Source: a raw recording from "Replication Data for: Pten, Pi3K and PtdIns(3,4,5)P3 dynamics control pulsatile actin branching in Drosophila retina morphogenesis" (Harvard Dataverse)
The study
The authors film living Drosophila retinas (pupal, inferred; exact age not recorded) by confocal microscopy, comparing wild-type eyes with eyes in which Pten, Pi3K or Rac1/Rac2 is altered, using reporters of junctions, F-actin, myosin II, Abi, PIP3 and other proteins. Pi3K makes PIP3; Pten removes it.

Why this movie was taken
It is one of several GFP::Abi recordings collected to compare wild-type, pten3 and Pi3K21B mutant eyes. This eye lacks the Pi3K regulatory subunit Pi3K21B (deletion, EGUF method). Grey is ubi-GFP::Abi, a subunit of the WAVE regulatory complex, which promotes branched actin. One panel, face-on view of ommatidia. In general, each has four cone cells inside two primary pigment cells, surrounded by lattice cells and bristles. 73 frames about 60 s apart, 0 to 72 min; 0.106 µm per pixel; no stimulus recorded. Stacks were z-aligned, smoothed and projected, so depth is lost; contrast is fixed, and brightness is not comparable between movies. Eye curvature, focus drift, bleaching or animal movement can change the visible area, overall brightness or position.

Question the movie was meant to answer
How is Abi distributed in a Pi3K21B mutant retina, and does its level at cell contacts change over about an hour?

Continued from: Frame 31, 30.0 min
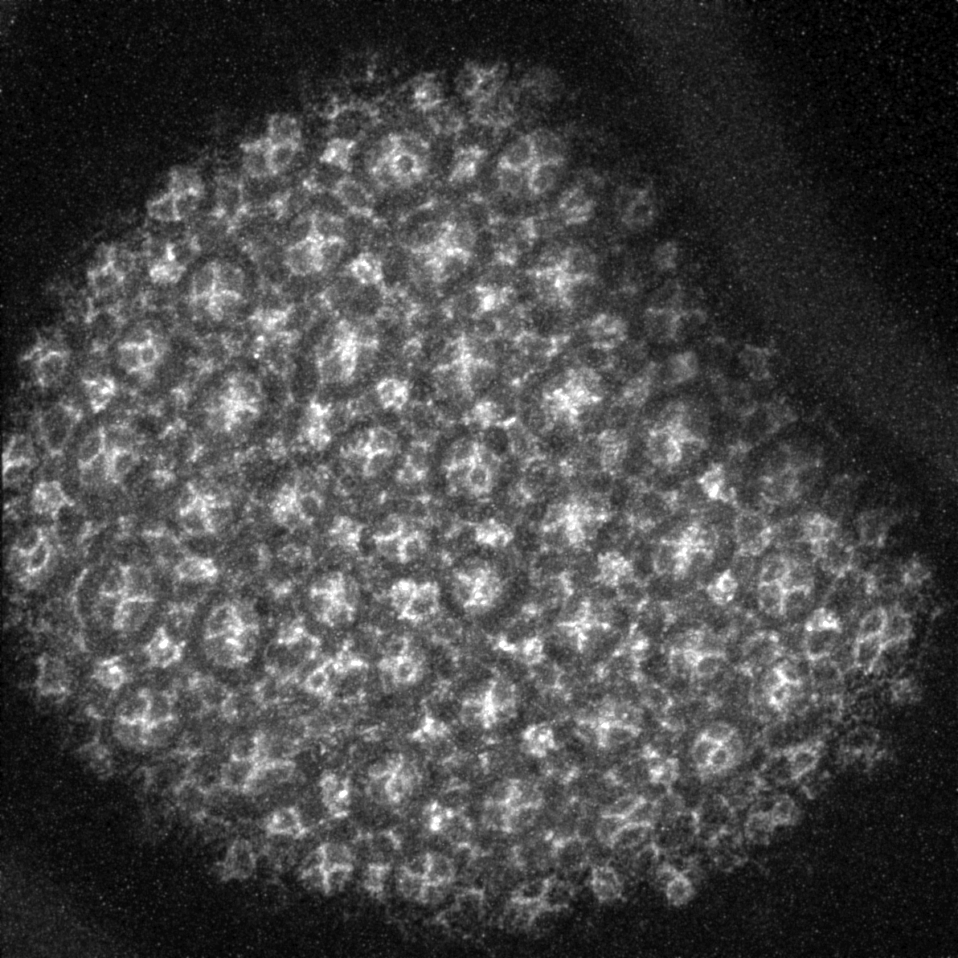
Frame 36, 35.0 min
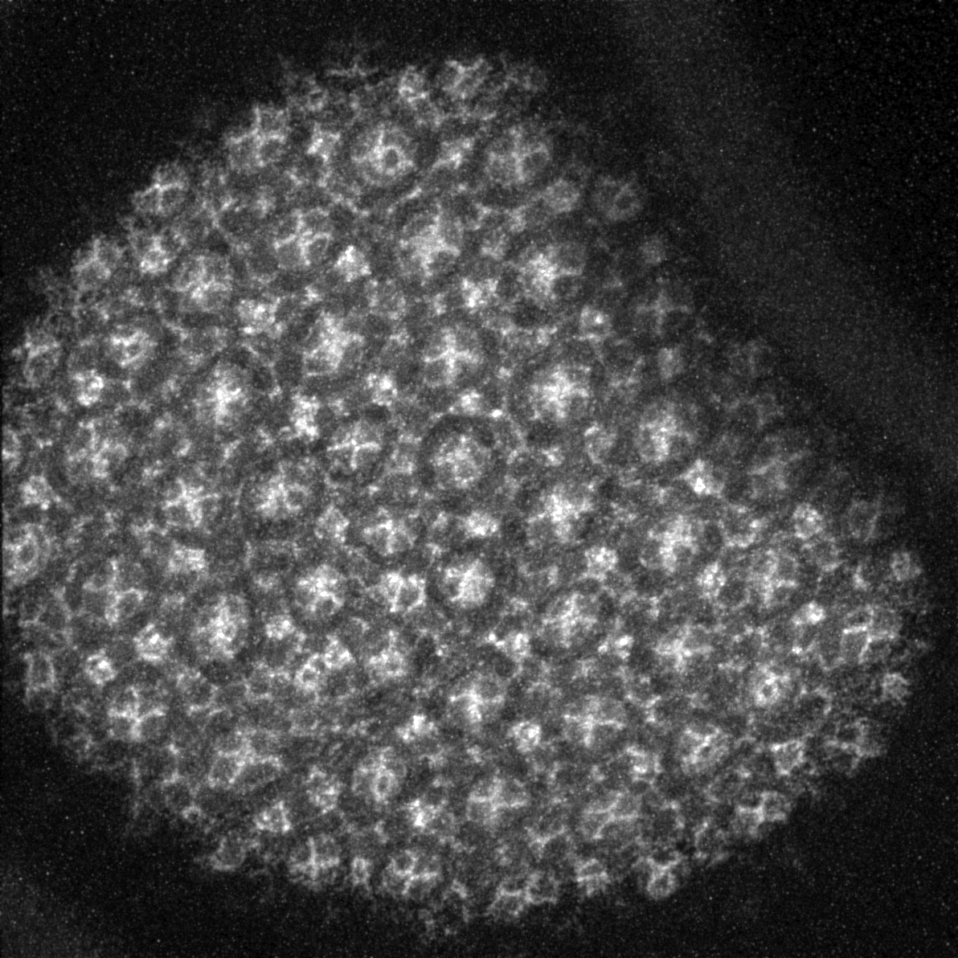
The central ommatidium's cone cells keep their Abi arrangement while individual frames show it with varying clarity. The off-centre ring is visible at 31 to 32 min, looks like a blurred rosette at 33 min and is hidden in a speckled disc by 35 min, yet combining neighbouring minutes still shows the ring and its arms in place. Around it, the primary pigment cells form a darker, clearer surround. The adjacent cone-cell group keeps a cross and another just above sharpens its own. Abi is therefore not secured as spreading away from these contacts; speckle, or a small change of depth in this unit, is the simpler reading.

The Abi-rich contact above the unit shortens from a line of about 2 µm at 30 min to a spot of about 1.5 µm by 34 to 35 min, while its Abi stays at a similar level. The contact itself may be shortening slightly, or presenting less of its length. Elsewhere, cone-cell and probable bristle groups keep their neighbours and their Abi, so Pi3K21B loss still leaves the overall pattern intact.

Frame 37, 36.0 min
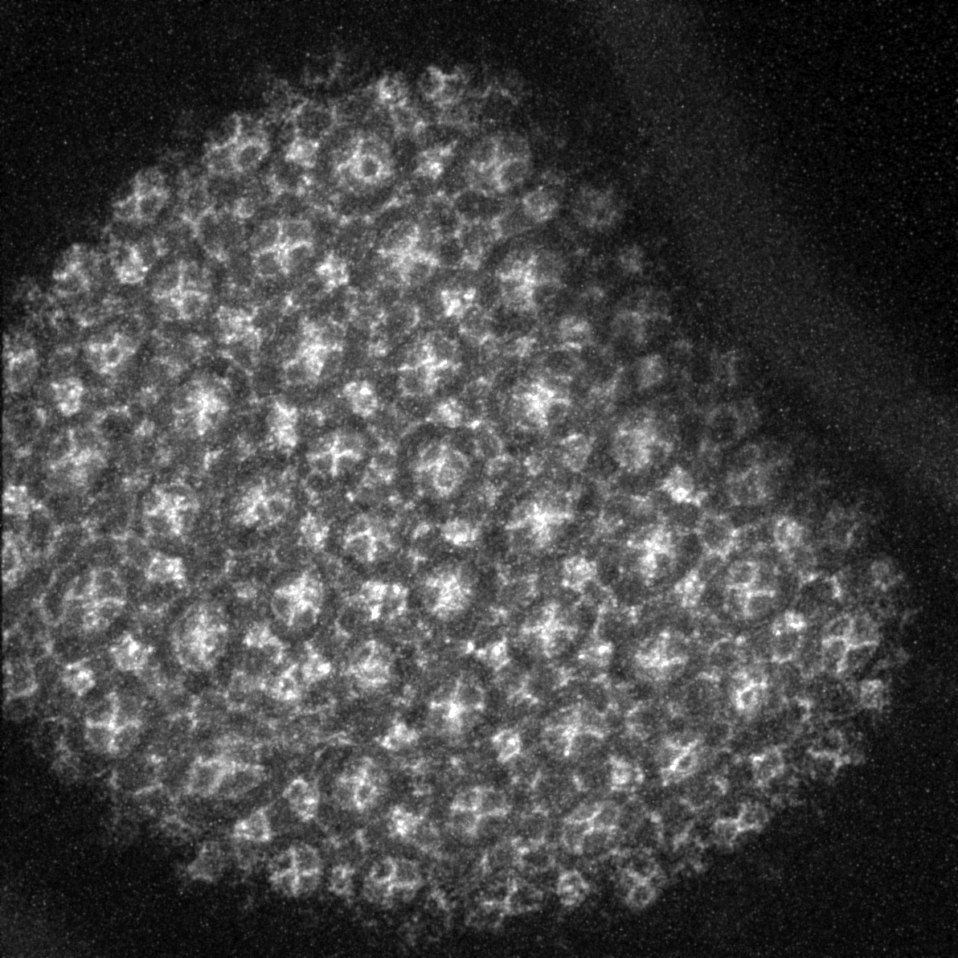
The central unit's ring of Abi is plain again at 36 min, with an arm running from it, after the speckled disc at 35 min. Its quick reappearance in the same place fits an arrangement that the cone cells kept throughout, rather than WAVE complex leaving these contacts and returning.

The eye also shifts about 2 µm as a nearly rigid sheet. Similar shifts came at about 12, 18, 24 and 30 min, so the eye or the animal is being displaced about every six minutes. Any rise and fall of Abi on that timescale must be separated from this movement before it is called a pulse.

Other units change in different directions. One cone-cell group farther up resolves into a clearer cross, while a group below the central unit loses its cross-like pattern to a blurred mesh; the adjacent group keeps its cross. Cells keep their neighbours. Contacts and diffuse Abi have dimmed together by about a tenth since the start, so Abi is not being lost selectively from contacts without Pi3K21B, though bleaching or depth could hide a smaller change.

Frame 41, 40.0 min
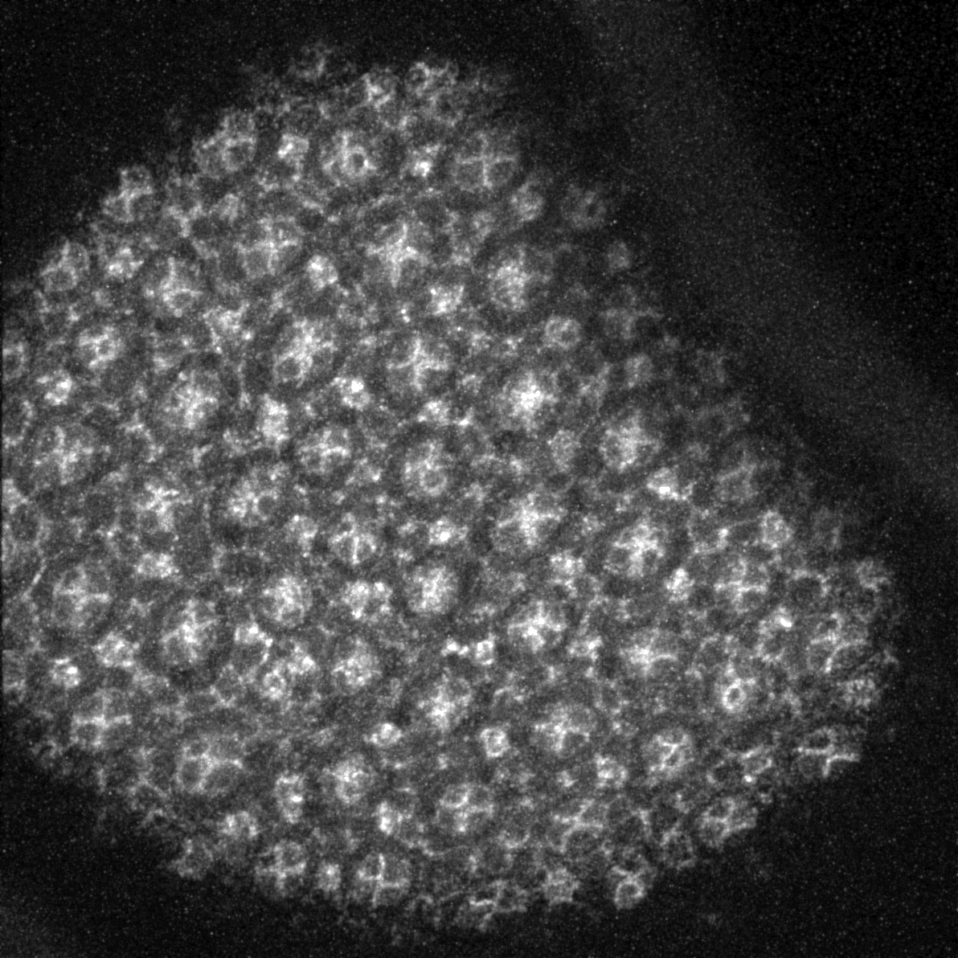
The central unit's cone cells keep their ring and arms of Abi, although single frames again show a ring at 36 to 37 min, a branched pattern at 38 min, a speckled disc at 39 min and a ring at 40 min. Combining neighbouring minutes shows the ring throughout, so this sequence is not WAVE complex cycling among membranes. The eye drifts by little more than 1 µm.

Two units below, a lattice contact joining a probable bristle group looks spotty at 36 to 37 min and more continuous at 38 to 39 min. Its contrast rises by only about 15 to 20%, and it does not fall back by 40 min, so this is no cycle of gain and loss.

A lattice contact to the right of that one gives the clearer change. It was a crisp, Abi-rich line at 16 to 23 min and is now broken and faint, its contrast down by about a quarter, while the bright bristle cluster at its end persists. Slow loss of Abi, or a change in how much of this contact lies in the sampled depth, could explain it. Cells keep their neighbours, and overall contact Abi persists without Pi3K21B.

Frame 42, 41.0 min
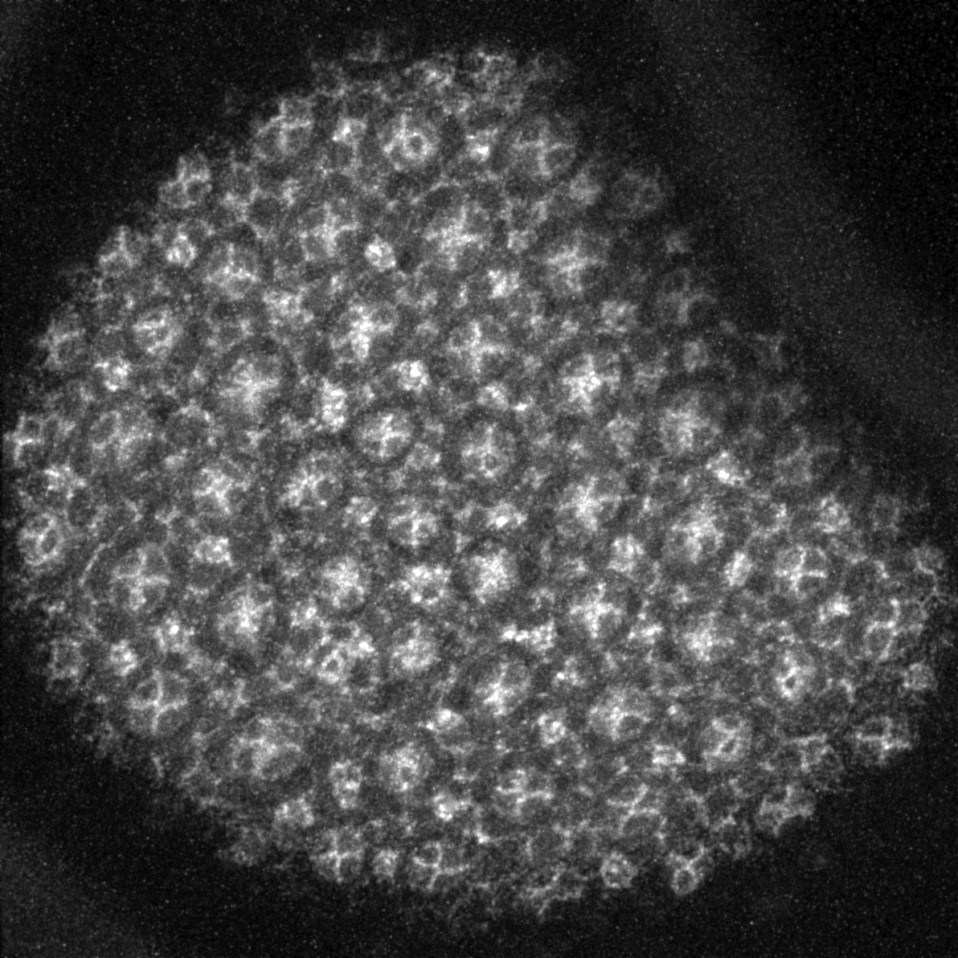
The retina is carried about 6 to 7 µm in this minute as a nearly rigid sheet, and its cells keep their neighbours and most of their Abi. Cone-cell and probable bristle groups at opposite margins travel almost together, so the animal or eye probably moved, or was re-centred, rather than the tissue flowing.

Near the newly exposed margin, a thin Abi-rich strand curving past one cone-cell group appears nearly twice as long, reaching about 9 µm. It could be a pigment-lattice boundary or a bristle process. Movement and tilt bringing more of it into the projection is likelier than such rapid growth or WAVE recruitment.

The central unit looks more branched, with its ring still recognisable below the branches, while a cone-cell group near the advancing edge keeps its distinct ring. The lattice contact two units below holds the same level as a minute earlier, so its Abi survives the movement rather than being recruited afresh. Contact Abi still persists without Pi3K21B.

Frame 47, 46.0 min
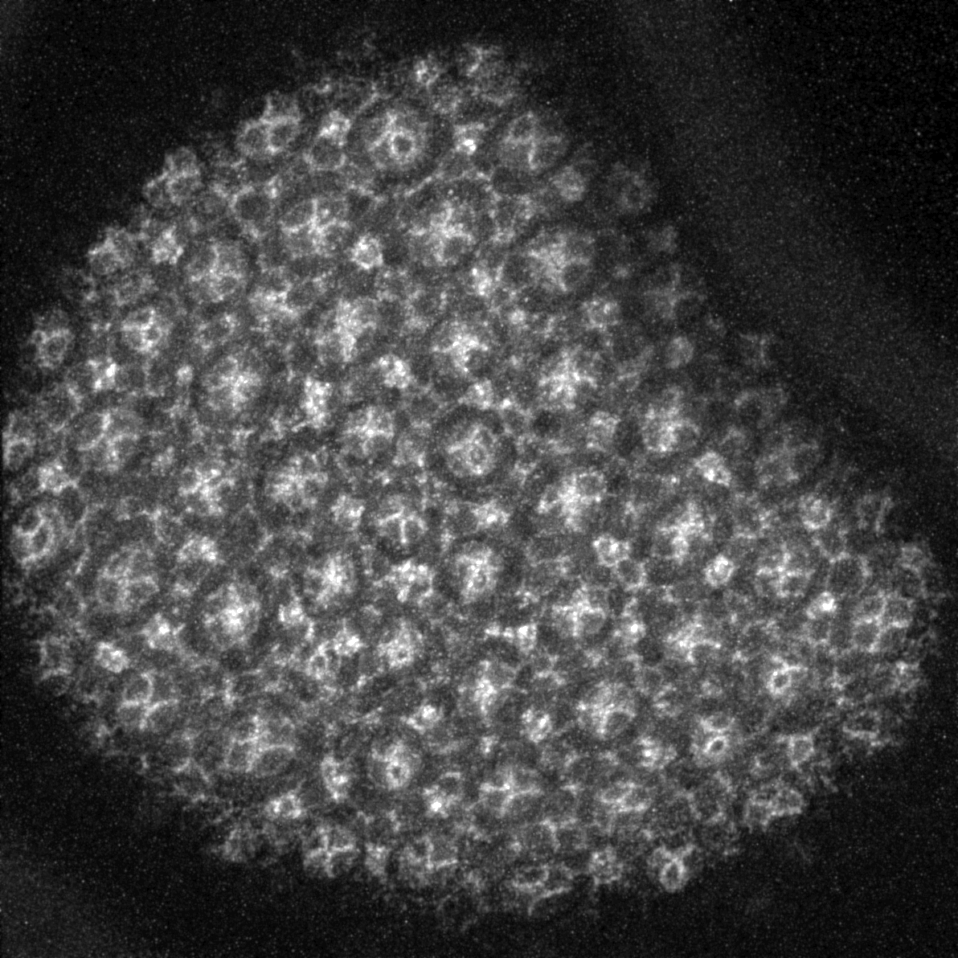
The retina holds its neighbours and its unit-by-unit Abi pattern while it drifts about 1.5 µm. The ommatidium followed as central from the start, set inside a dark primary-pigment surround, looks branched at first, then like blurred loops, and shows a compact ring by 46 min. Combined over neighbouring minutes, its ring and arms are present all along, so the cone cells have not rebuilt their contacts. Two groups toward the lower margin also show small rings, whereas one near the left margin loses its crisp cross to a mesh. Rings in several units point to a common feature of cone-cell apices, or of the depth sampled there, rather than a WAVE event peculiar to one unit.

A probable bristle group to the right of that unit shows several Abi spots around a dimmer centre, more clearly from 44 min; a similar outline was present before, so it is not a new structure. The lattice contact two units below the ringed unit weakens at 44 min and is strongest at 45 min. Change at the frame rate is too fast to sample properly, so it is not evidence of recruitment. Contact Abi persists overall.

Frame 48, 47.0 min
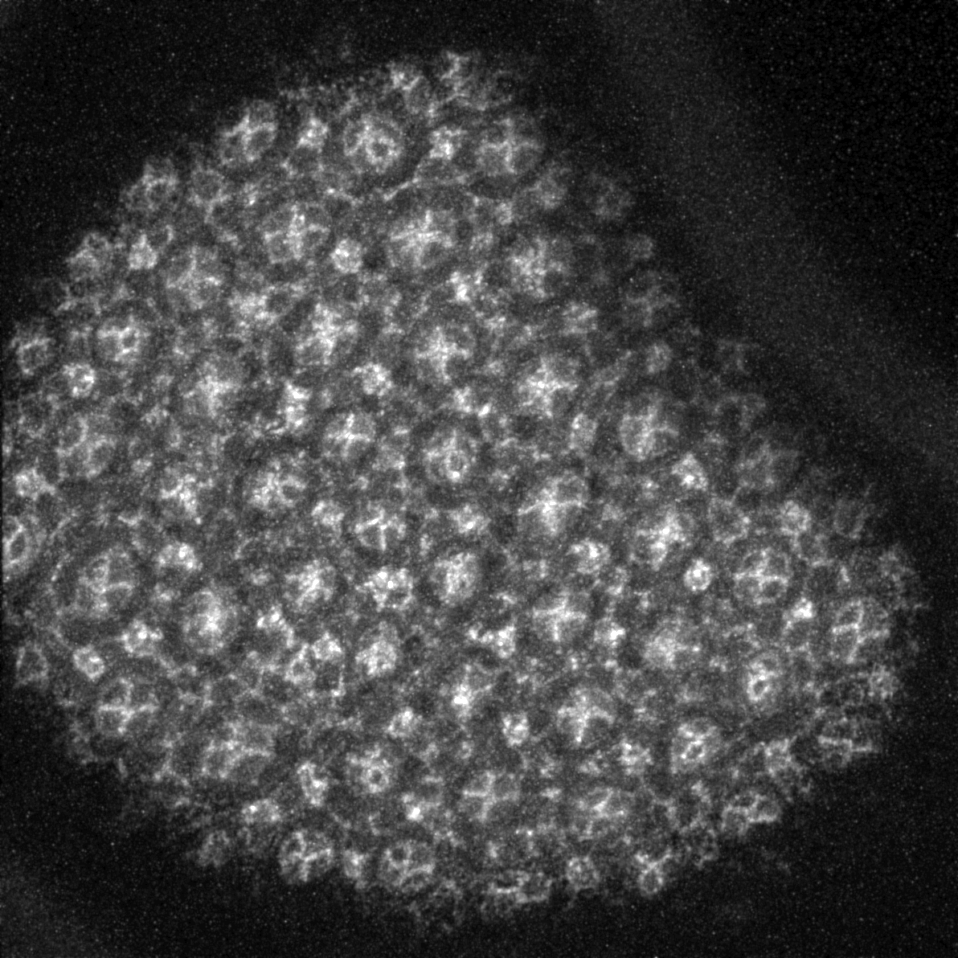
Several cone-cell groups now show Abi as clear crosses, while others look less structured in the same minute, so the retina is again changing in appearance unit by unit rather than gaining or losing Abi as a whole. Crosses are clear in a group to the left of and below the ringed central ommatidium, and in groups near both side margins. The unit directly below the ringed one remains a bright, speckled mesh, and a group farther right goes from branched to diffuse. The cells keep their neighbours as the eye shifts about 2 to 2.5 µm, so small differences in depth or tilt probably explain much of this scatter.

The ringed central unit keeps its compact ring, with a brighter spot on one edge. That could be local WAVE recruitment at a cone-cell vertex, but one frame cannot show it. The lattice contact two units below it is slightly more broken, within its earlier flicker. Without Pi3K21B, cone-cell and probable bristle contacts still retain Abi, and this minute gives no evidence for or against pulsing.

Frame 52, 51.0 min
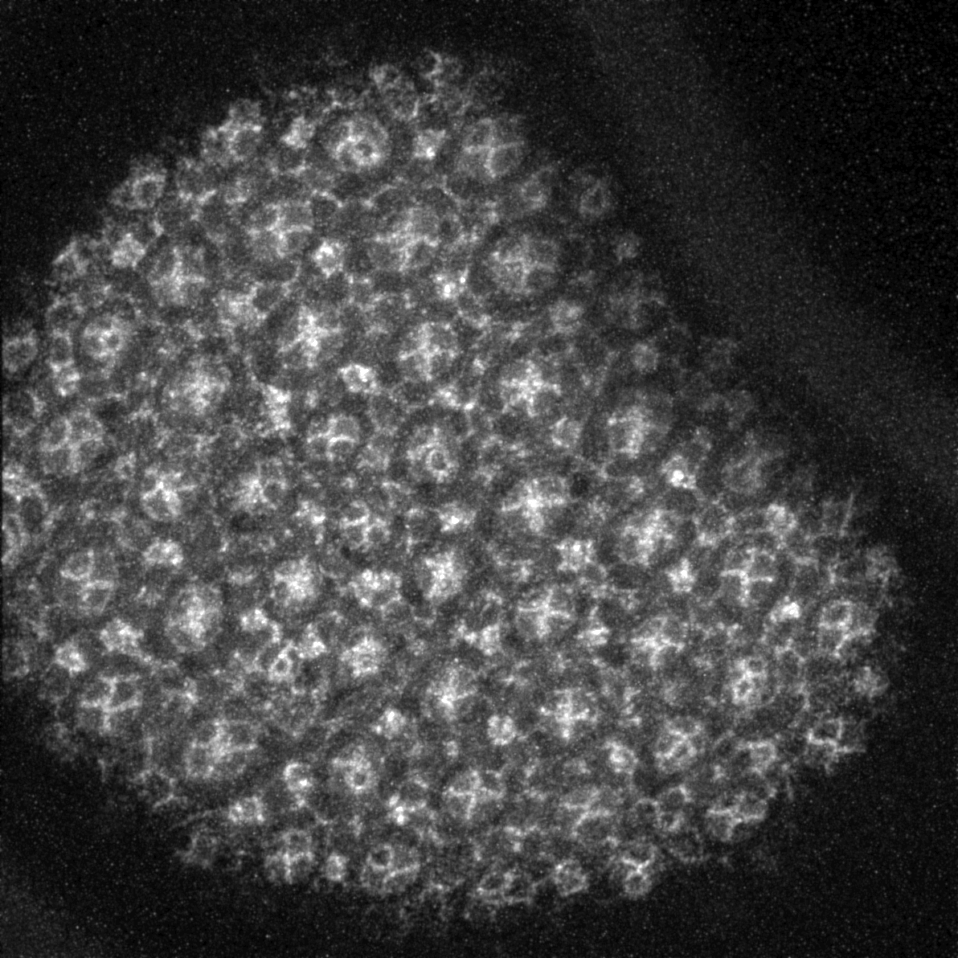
The cone cells of neighbouring ommatidia keep their own Abi arrangements while the retina drifts only about 1.6 µm. The group to the left of and below the ringed central unit looks three-armed at 49 to 50 min and like a fragmented rosette at 51 min, but combining neighbouring minutes still gives its cross with a loop on one side, so its contacts have kept their Abi. The ringed unit itself keeps its ring, less distinct at 49 min. The unit directly below stays a bright mesh with a star-like centre. These groups differ from one another persistently, whereas their minute-to-minute changes are mostly within single-frame noise.

Farther down and to the left, a probable bristle group's Abi looks like a clump, then a triangular loop by 48 to 49 min and a rounder ring by 50 to 51 min. The loop can already be seen earlier, so it probably outlines one bristle-group cell that is present throughout rather than being newly formed. A thin strand beside it disappears after 47 min, too briefly seen to identify. Contact Abi persists overall without Pi3K21B, with no secure pulse.

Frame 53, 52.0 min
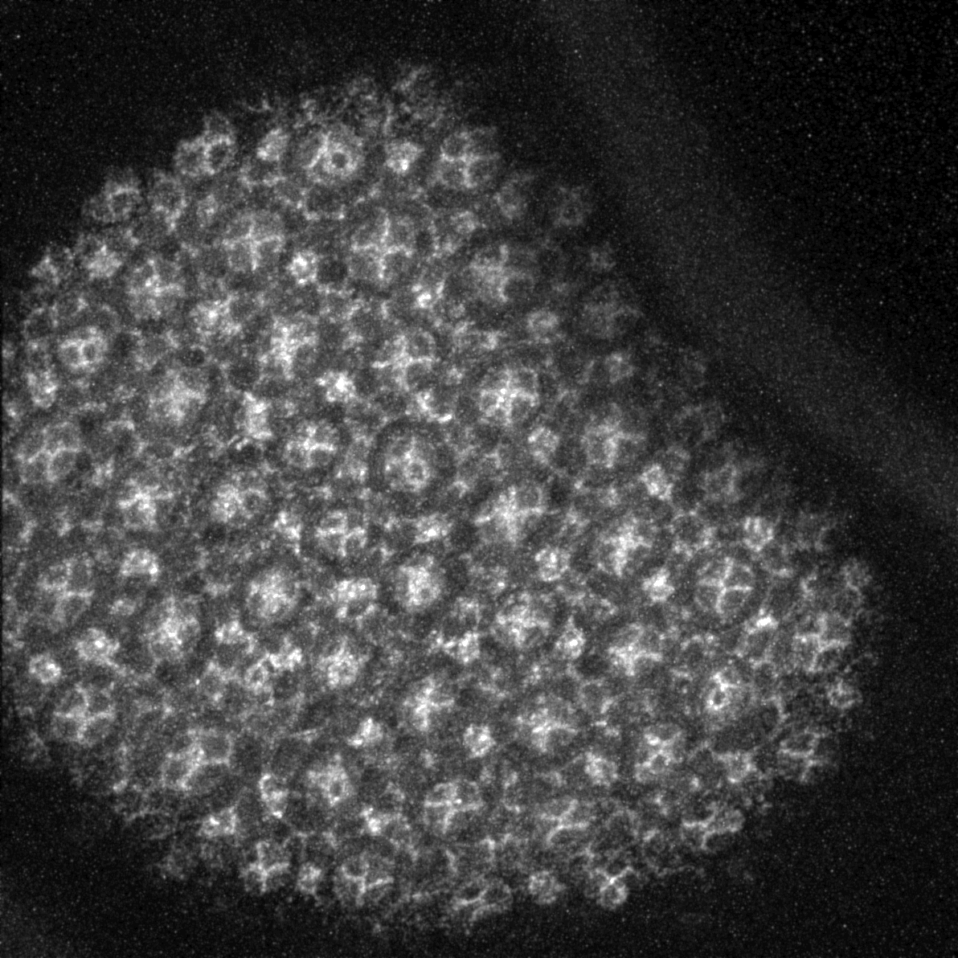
The retina keeps its cell arrangement as the eye shifts about 3 µm, nearly as a rigid sheet, one more in the series of displacements about six minutes apart. The cone cells to the left of and below the ringed central unit again show a recognisable cross in place of the fragmented rosette at 51 min, which fits contacts that never lost their Abi. The unit directly below the ringed one looks like a compact patch, while the ringed unit keeps its ring inside a better-defined dark primary-pigment surround.

Above the ringed unit, the lattice contact that has stayed Abi-rich since the start looks more like a short, bright line than a spot. Its Abi level is almost unchanged from the minute before, so the line more likely reflects how much of the contact is in view than new WAVE recruitment. The probable bristle ring farther down and to the left is less clear, as expected if depth changes slightly. Contact Abi persists overall without Pi3K21B.

